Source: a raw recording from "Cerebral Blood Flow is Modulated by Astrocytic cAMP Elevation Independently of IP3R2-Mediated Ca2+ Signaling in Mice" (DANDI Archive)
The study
Astrocytes wrap the brain's blood vessels. The authors ask whether a rise in astrocyte cAMP changes vessel diameter, and whether this needs calcium release through IP3R2. Mouse cortical astrocytes were given bPAC, a bacterial enzyme that makes cAMP under blue light; astrocyte cAMP, astrocyte calcium or labelled plasma was imaged.

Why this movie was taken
It is one of a set of cAMP recordings from bPAC and control mice given blue pulses of 200 ms, 1 s or 3 s. This is a control mouse (C57BL/6j female, 11 weeks, ketamine-xylazine) given 200 ms; what the controls expressed in place of bPAC is not stated. Somatosensory cortex is seen from above with a one-photon macroscope (560 nm excitation). Pink Flamindo in astrocytes brightens as cAMP rises; vessels are dark and single cells are not resolved. Left: fluorescence. Right: smoothed change from the first 18 s (mid-grey none, white brighter, black dimmer; ±12%). Blue light is on at 18.9 to 19.1 s; an even flash then is light leaking into the camera. The clip is a 0 to 119.2 s excerpt, four 5 Hz frames averaged per frame (0.8 s apart). Motion and bleaching are uncorrected; blood volume, movement and bleaching also alter brightness. Scale not recorded.

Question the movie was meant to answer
Without bPAC stimulation, does the cAMP indicator signal or the appearance of the vessels change after a brief blue pulse, and if so when and where?

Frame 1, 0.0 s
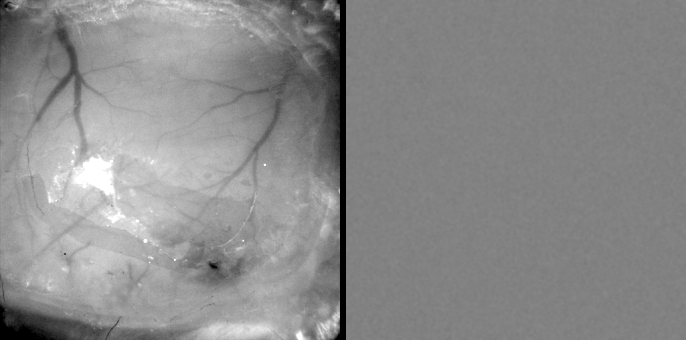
Astrocytes tile this patch of somatosensory cortex and press their endfeet against its vessels, so a change in their chemistry could reach the vessel wall. In astrocytes generally, adenylyl cyclases make cAMP, often downstream of noradrenaline or adenosine receptors, and phosphodiesterases break it down. Pink Flamindo reports the balance as a signal pooled over many cells. Ketamine-xylazine probably keeps noradrenergic drive low, since xylazine suppresses noradrenaline release.

Two large surface vessels branch and taper over the cortex; they are dark because haemoglobin absorbs the excitation and emitted light, and this view alone cannot tell arteries from veins. The same absorption means that dilation or extra blood could dim the tissue without any fall in cAMP. The very bright patch where one trunk's branch ends may be dense indicator expression or damaged, autofluorescent tissue, so its brightness cannot be read as high cAMP.

Without bPAC, the 200 ms pulse has no introduced cyclase to activate. The test is whether light itself, through heating or native photosensitivity, alters astrocytes or vessels. For now the system is at rest: the change map is nearly uniform across cortex and vessels, with no local departure from the pre-pulse average.

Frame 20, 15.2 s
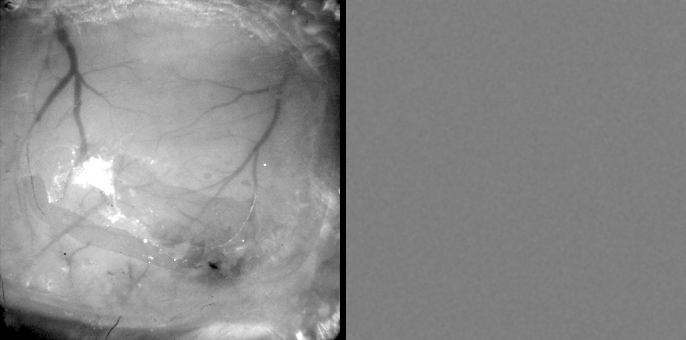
The astrocytes show no rise in their pooled cAMP signal in these 15 s before the pulse. The change map stays close to mid-grey apart from fine noise, with no patch, wave or vessel-shaped band emerging. A flat signal does not mean idle enzymes: cyclases and phosphodiesterases probably keep turning cAMP over at matched rates. Opposite changes in neighbouring cells, or ones confined to endfeet, could cancel in this pooled view.

The surface vessels keep the same outlines and darkness, so neither tone nor blood volume shifts enough to see. Slow arteriolar vasomotion, near 0.1 Hz in other work (PMC11023696), would have fitted one or two cycles into this interval; if present, it is too small to resolve here.

Since these frames belong to the averaging window itself, the map is bound to centre near zero. Within the window, however, the cortex already slides from about 0.2% above the average to about 0.2% below it. This even, gradual loss is probably bleaching of the indicator, and it means that a slow dimming was under way before any blue light arrived.

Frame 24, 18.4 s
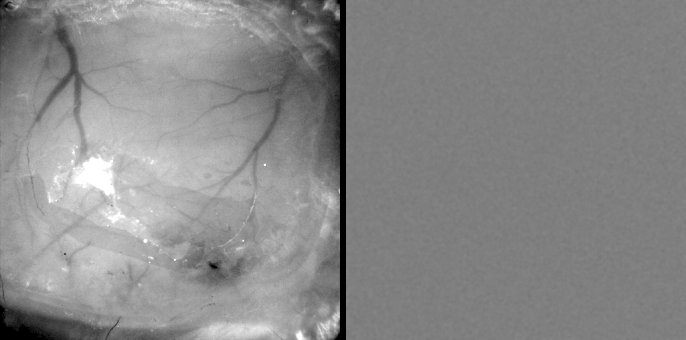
The astrocytes show no cAMP rise as the pulse approaches; the cortex sits about 0.1% below the average, in line with the slow dimming already in progress. The large surface vessels keep their outlines and darkness, so no change in tone or blood volume is visible there.

One slender vessel beside a large trunk may just be starting to move. A barely detectable pair of lines, pale on the side away from the trunk and dark on the side toward it, begins to emerge along its path at 17.6 to 18.4 s. Paired edges of this kind fit a small sideways shift better than a change in calibre, and this start comes before any blue light.

No flash of leaked light is evident, so the pulse has yet to come. This frame therefore says nothing about a response: the test lies in the seconds that follow.

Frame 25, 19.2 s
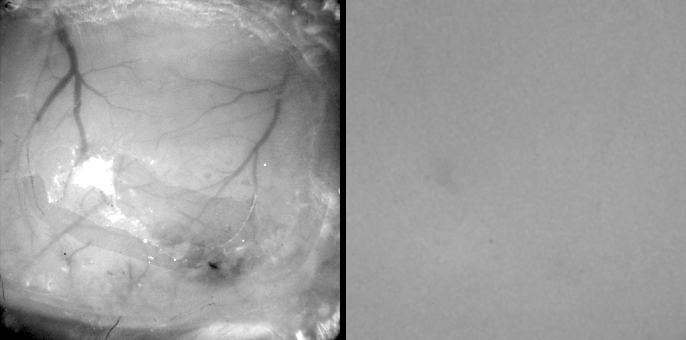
The astrocytes give no sign of a cAMP response here: the pulse has arrived, and the sudden step of roughly 3% on the change map is best read as blue light leaking into the camera. It appears within a single frame across cortex, vessels and window margins, whereas a Pink Flamindo response should follow the astrocytes that express it and probably build over seconds as cyclases outpace phosphodiesterases.

The very bright patch rises less than its surroundings. That does not mean its cells lost cAMP: the same added light makes a smaller fraction of a strong baseline.

The surface vessels keep their calibre and branching, so no dilation or constriction is visible, though smooth muscle has had almost no time to react. A small early change, or a brief effect of blue light on the indicator itself, could hide beneath the leak. The 18.4 s frame, lacking this step, evidently preceded the pulse and remains a baseline frame.

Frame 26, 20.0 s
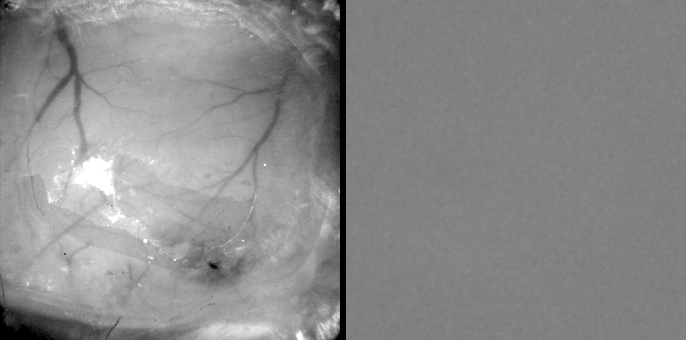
The astrocytes' pooled signal is almost back to its earlier level, but a trace of extra brightness remains. Most of the flash vanishes with the blue light, as leaked light must; about 0.3% is left over the cortex, roughly four times the ordinary frame-to-frame flicker. It is stronger over cortex than over the window margins, more unevenly than the flash, so it seems to come from fluorescent tissue rather than stray light.

The indicator itself is the likeliest source. Pink Flamindo is built on mApple (PMC5544736), and another mApple-based sensor, R-GECO1, brightens after blue light and relaxes with a half-life of about 0.6 to 0.9 s without any change in its ligand (PMC3586699). A brief native cAMP rise cannot be excluded from one frame, but it would have to peak and clear unusually fast.

The large surface vessels keep their calibre and darkness, and no broad vessel-shaped band marks early dilation or added blood. Slower effects of light on smooth muscle could still develop over the next seconds.

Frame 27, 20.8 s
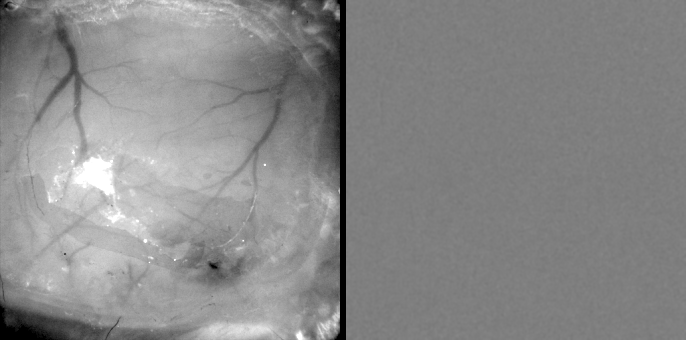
The astrocytes' pooled signal is back at its pre-pulse level about 1.7 s after the blue light ended: the faint extra brightness of 20.0 s has gone and the change map is flat over the cortex apart from fine noise. The large surface vessels keep their calibre and darkness, with no broad band to suggest altered tone or blood volume.

A loss this quick suits an indicator relaxing after blue light better than cAMP, which phosphodiesterases would have to break down before the sensor released it. It also makes a sustained native response less likely, at least one large enough to survive pooling. A vascular route stays open. In mice without any light-sensitive protein, under the same ketamine-xylazine anaesthesia, blue light can relax smooth muscle and dilate surface arterioles with almost no heating, and even a single 100 ms pulse through a fibre was enough (PMC5290324). Whether this pulse delivered comparable energy is not recorded.

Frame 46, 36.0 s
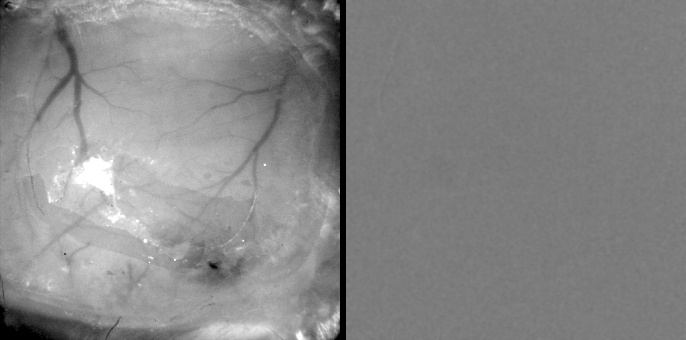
The astrocytes show no pooled cAMP rise in the 17 s after the pulse, long enough that even a response building over seconds should have begun. The cortex on the change map drifts to almost half a percent below baseline by 36.0 s, continuing the slow loss that preceded the pulse; bleaching probably explains most of it, though a little extra blood or less cAMP would look the same.

One slender vessel beside a large trunk visibly shifts. A thin pale line along its path, already just detectable before the pulse, strengthens sharply at about 23 to 25 s and is down to roughly half by 36.0 s. A dark line accompanies it on the side toward the trunk. A narrowing vessel should simply lose darkness, whereas a vessel sliding sideways uncovers tissue on one side and covers it on the other, so a small shift toward the trunk fits better. The trunk next to it does not move, so the shift is local; its early start argues against the light as its cause.

The large vessels keep their calibre to within about 1%, so no light-driven dilation of them is visible.

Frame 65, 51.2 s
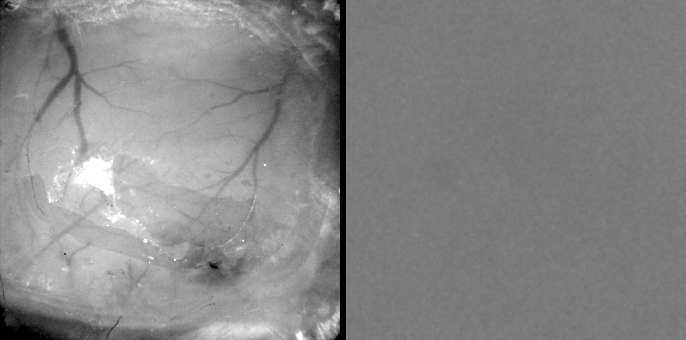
The astrocytes still show no pooled cAMP rise 32 s after the pulse. The cortex on the change map stays about half a percent below baseline, so even a slow native response, with cyclases outpacing phosphodiesterases over tens of seconds, finds no support here. The deficit hardly deepens between 36.0 and 51.2 s, and bleaching or a little extra blood remains as plausible as less cAMP. A faint darker spot over the very bright patch, about 0.3% below its surroundings, is probably bleaching too.

The slender vessel beside the large trunk slides back gradually: its pale line weakens through about 45 s and is close to baseline by 51.2 s. It therefore nearly regains its former position, which fits a small movement that reversed. Near the other trunk's lower branch and in the tissue below the patch, separate fine pale marks have begun to grow slowly, so more than one spot in the window is shifting slightly. The large vessels keep their calibre to within about 1%, with no delayed dilation visible.

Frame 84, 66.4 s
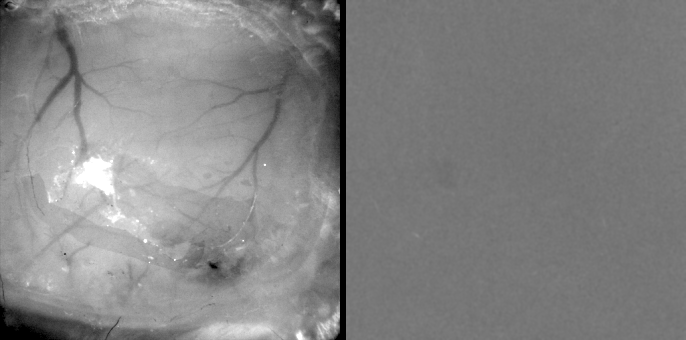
The astrocytes still show no pooled cAMP rise 47 s after the pulse; instead the cortex dims faster than before, from about half a percent below baseline at 51.2 s to about 1.1% at 66.4 s. The loss is broad, with no spreading front, and slightly smaller over the large vessels than over the cortex between them. Bleaching of Pink Flamindo probably contributes, but bleaching under steady light should slow rather than speed up. A small rise in blood volume, a fall in resting cAMP, or a change in lamp output or focus may therefore add to it. The start of the faster phase, more than 30 s after the pulse, gives no clear link to the light.

The very bright patch loses a slightly larger share than the cortex around it, its darker spot on the map growing clearer from about 56 s to 66.4 s. Across the whole window brighter regions lose a larger percentage, as would happen if a constant background is counted in every brightness, so the patch need not bleach faster than its neighbours. This is weak evidence for a local cAMP fall.

The large vessels keep their calibre to within about 2%, and the slender vessel beside one trunk stays close to its original position.

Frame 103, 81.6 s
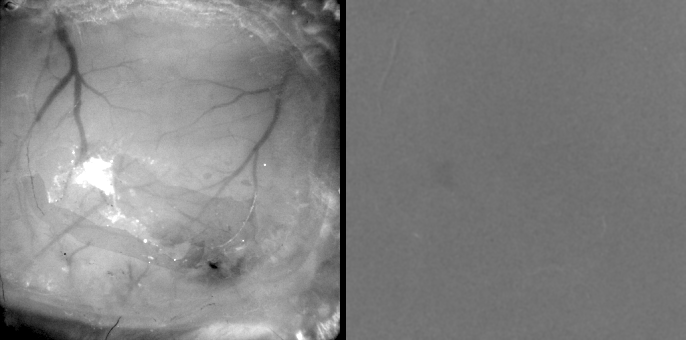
The astrocytes still show no pooled cAMP rise a minute after the pulse. The cortex continues its broad dimming, to about 1.5% below baseline by 81.6 s, and the spot over the very bright patch stays clear without spreading. Bleaching remains the simplest main explanation for both, although extra blood or less cAMP could add to the cortical loss.

The slender vessel beside one large trunk shifts again. Its pale line, with the dark line on the side toward the trunk, returns at the same place from about 71 to 72 s and is strong from about 75 s to 81.6 s. Its return with no new blue pulse further weakens any link to the light. The same paired edges again favour a small sideways movement over narrowing, and the roughly 50 s between episodes is far longer than a 0.1 Hz vasomotor cycle. The fine arcs near the other trunk's lower branch and below it have been strengthening slowly rather than recurring, so they probably reflect a separate, gradual settling of the tissue. The large vessels keep their calibre to within about 2%.

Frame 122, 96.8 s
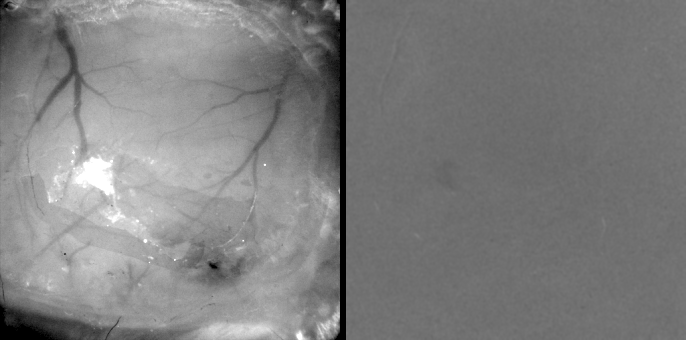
The astrocytes still show no pooled cAMP rise 78 s after the pulse. The cortex dims further, from about 1.5% to almost 1.9% below baseline, and the spot over the very bright patch is a little clearer without spreading into neighbouring tissue. Continued bleaching explains both most simply; a cAMP fall shared among coupled astrocytes would not obviously stop at that patch's borders.

The slender vessel beside the large trunk stays displaced throughout, its paired pale and dark lines only slightly weaker at 96.8 s than at 81.6 s. The displacement has now lasted about 25 s, too long for one phase of a 0.1 Hz vasomotor cycle, and so fits a held shift of position better than rhythmic narrowing. The arc near the other trunk's lower branch continues to strengthen slowly, and the fainter one below it remains. These separate places keep different time courses, so the tissue is probably deforming slightly rather than sliding as one piece. The large vessels keep their calibre to within about 2%, so no late dilation is visible.

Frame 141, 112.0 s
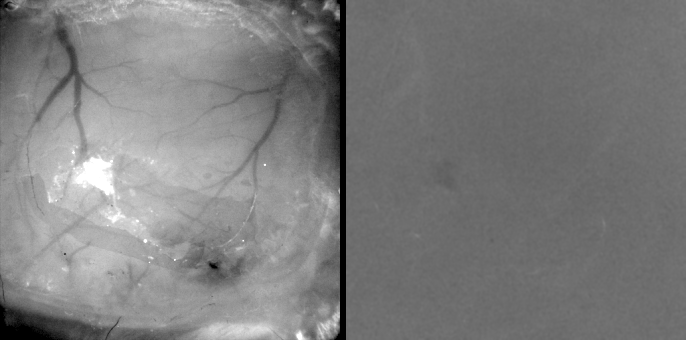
The astrocytes still show no pooled cAMP rise 93 s after the pulse. The cortex lies about 2% below baseline, its dimming now slower, and the spot over the very bright patch stays confined there, still best explained by bleaching.

The slender vessel beside the large trunk moves part of the way back: its pale line weakens after about 98 s, but roughly two thirds of it remains at 112.0 s. The arcs near the other trunk's lower branch and below it keep strengthening slowly. Because the slender vessel advances and retreats while the arcs only grow, one rigid shift of the whole tissue is unlikely; small local movements explain this better.

Both large trunks now look faintly paler than cortex on the change map, by about a third of a percent on the side of the bright patch and a quarter on the other. Slightly less blood could cause this. Bleaching explains it more simply, since dark vessels overlie less indicator and so have less fluorescence to lose, and the same pattern of smaller losses in darker places runs across the whole window. Their calibre is unchanged to within about 2%, and nothing suggests late dilation.

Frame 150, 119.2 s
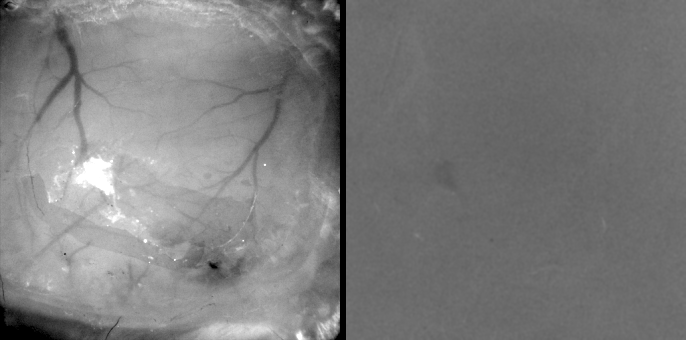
The astrocytes end the recording with no pooled cAMP rise, 100 s after the pulse. The cortex lies just over 2% below baseline, still dimming slowly, and the spot over the very bright patch deepens a little without spreading, as slow bleaching would predict.

Both trunks remain faintly paler than cortex on the change map, more clearly the one that leads to the patch. Because the contrast is tiny and the calibre unchanged to within about 2%, unequal bleaching remains likelier than constriction, though slightly less blood is possible. The slender vessel beside that trunk is still partly displaced, and the arc near the other trunk's lower branch is at its strongest, so small local movements have not fully reversed.

Overall, the changes clearly timed to the blue pulse in this control were the light leak and a trace of extra brightness, gone within about 2 s, that probably came from the indicator itself. The later changes were slow, or began before the light. A 200 ms pulse therefore evoked no visible sustained pooled cAMP rise or large-vessel response here, although endfoot-confined signals or very small calibre changes could escape this view.

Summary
Astrocytes cover cortical vessels with endfeet, and their cAMP level depends on cyclases making it and phosphodiesterases clearing it. Pink Flamindo reports that balance pooled over many cells; haemoglobin makes vessels dark. From 0 to 18.4 s the large vessels were steady, while the cortex was already dimming by about 0.3 to 0.4%. At 19.2 s the whole field rose about 3%, as leaked blue light would. About 0.3% remained over the cortex at 20.0 s and was gone by 20.8 s, too fast for most cAMP signals and probably a brief brightening of the indicator by blue light. No pooled cAMP rise followed during the next 100 s.

The cortex instead dimmed broadly: about 0.5% by 36.0 s, little more until about 51 s, faster to about 1.5% at 81.6 s, and just over 2% at 119.2 s. Other control recordings ended 1.5 to 2% lower as well, so bleaching is the likeliest main cause. A slender vessel beside one large trunk shifted slightly sideways from just before the pulse, most at about 24 s, slid back by about 51 s, shifted again from about 72 s, and had partly returned by the end. Both trunks became faintly paler than cortex, without calibre change beyond about 2%.

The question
Largely answered for this recording. Without bPAC, the 200 ms pulse produced no sustained pooled rise in the cAMP signal and no visible calibre change in the large vessels. The changes clearly timed to light were the flash at 19.2 s and the trace left over cortex at 20.0 s; 20.8 and 36.0 s show no delayed rise. By contrast, a bPAC mouse given a longer, 3 s pulse in the same study still stood about 15% above baseline seconds after the light ended. Later dimming (81.6, 119.2 s) began before the pulse as a slow drift, and its faster phase came more than 30 s after it. A small cAMP fall, endfoot-confined signals and small-vessel changes remain possible. One animal and one pulse also cannot establish a general absence of response.

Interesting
1. The cortex stayed slightly brighter for about a second after the light. Pink Flamindo derives from mApple (PMC5544736), and the mApple-based R-GECO1 brightens after blue light and relaxes in about a second (PMC3586699); the same mouse given 3 s showed a larger tail of the same distribution. I am moderately confident that this is photophysics. A cAMP-insensitive mutant of the indicator, given the same pulses, would test it.

2. A slender vessel shifted twice, about 50 s apart, while its neighbouring trunk stayed still. Paired pale and dark edges favour sideways movement over narrowing, and the start before the pulse argues against light; confidence is moderate. The vessel may lie in a layer that moves separately, such as the dura. Motion-corrected two-photon imaging of labelled plasma would show this.

3. Dimming was not a simple decay: it sped up between about 52 and 67 s. Percentage loss was larger in brighter tissue and smaller over vessels, as bleaching over a constant background would give, so neither faster bleaching in the bright patch nor trunk narrowing is needed. Extra blood, falling cAMP or lamp drift could explain the faster phase; confidence is low. Recordings without blue light, a cAMP-insensitive red protein and reflectance imaging for blood volume would help.

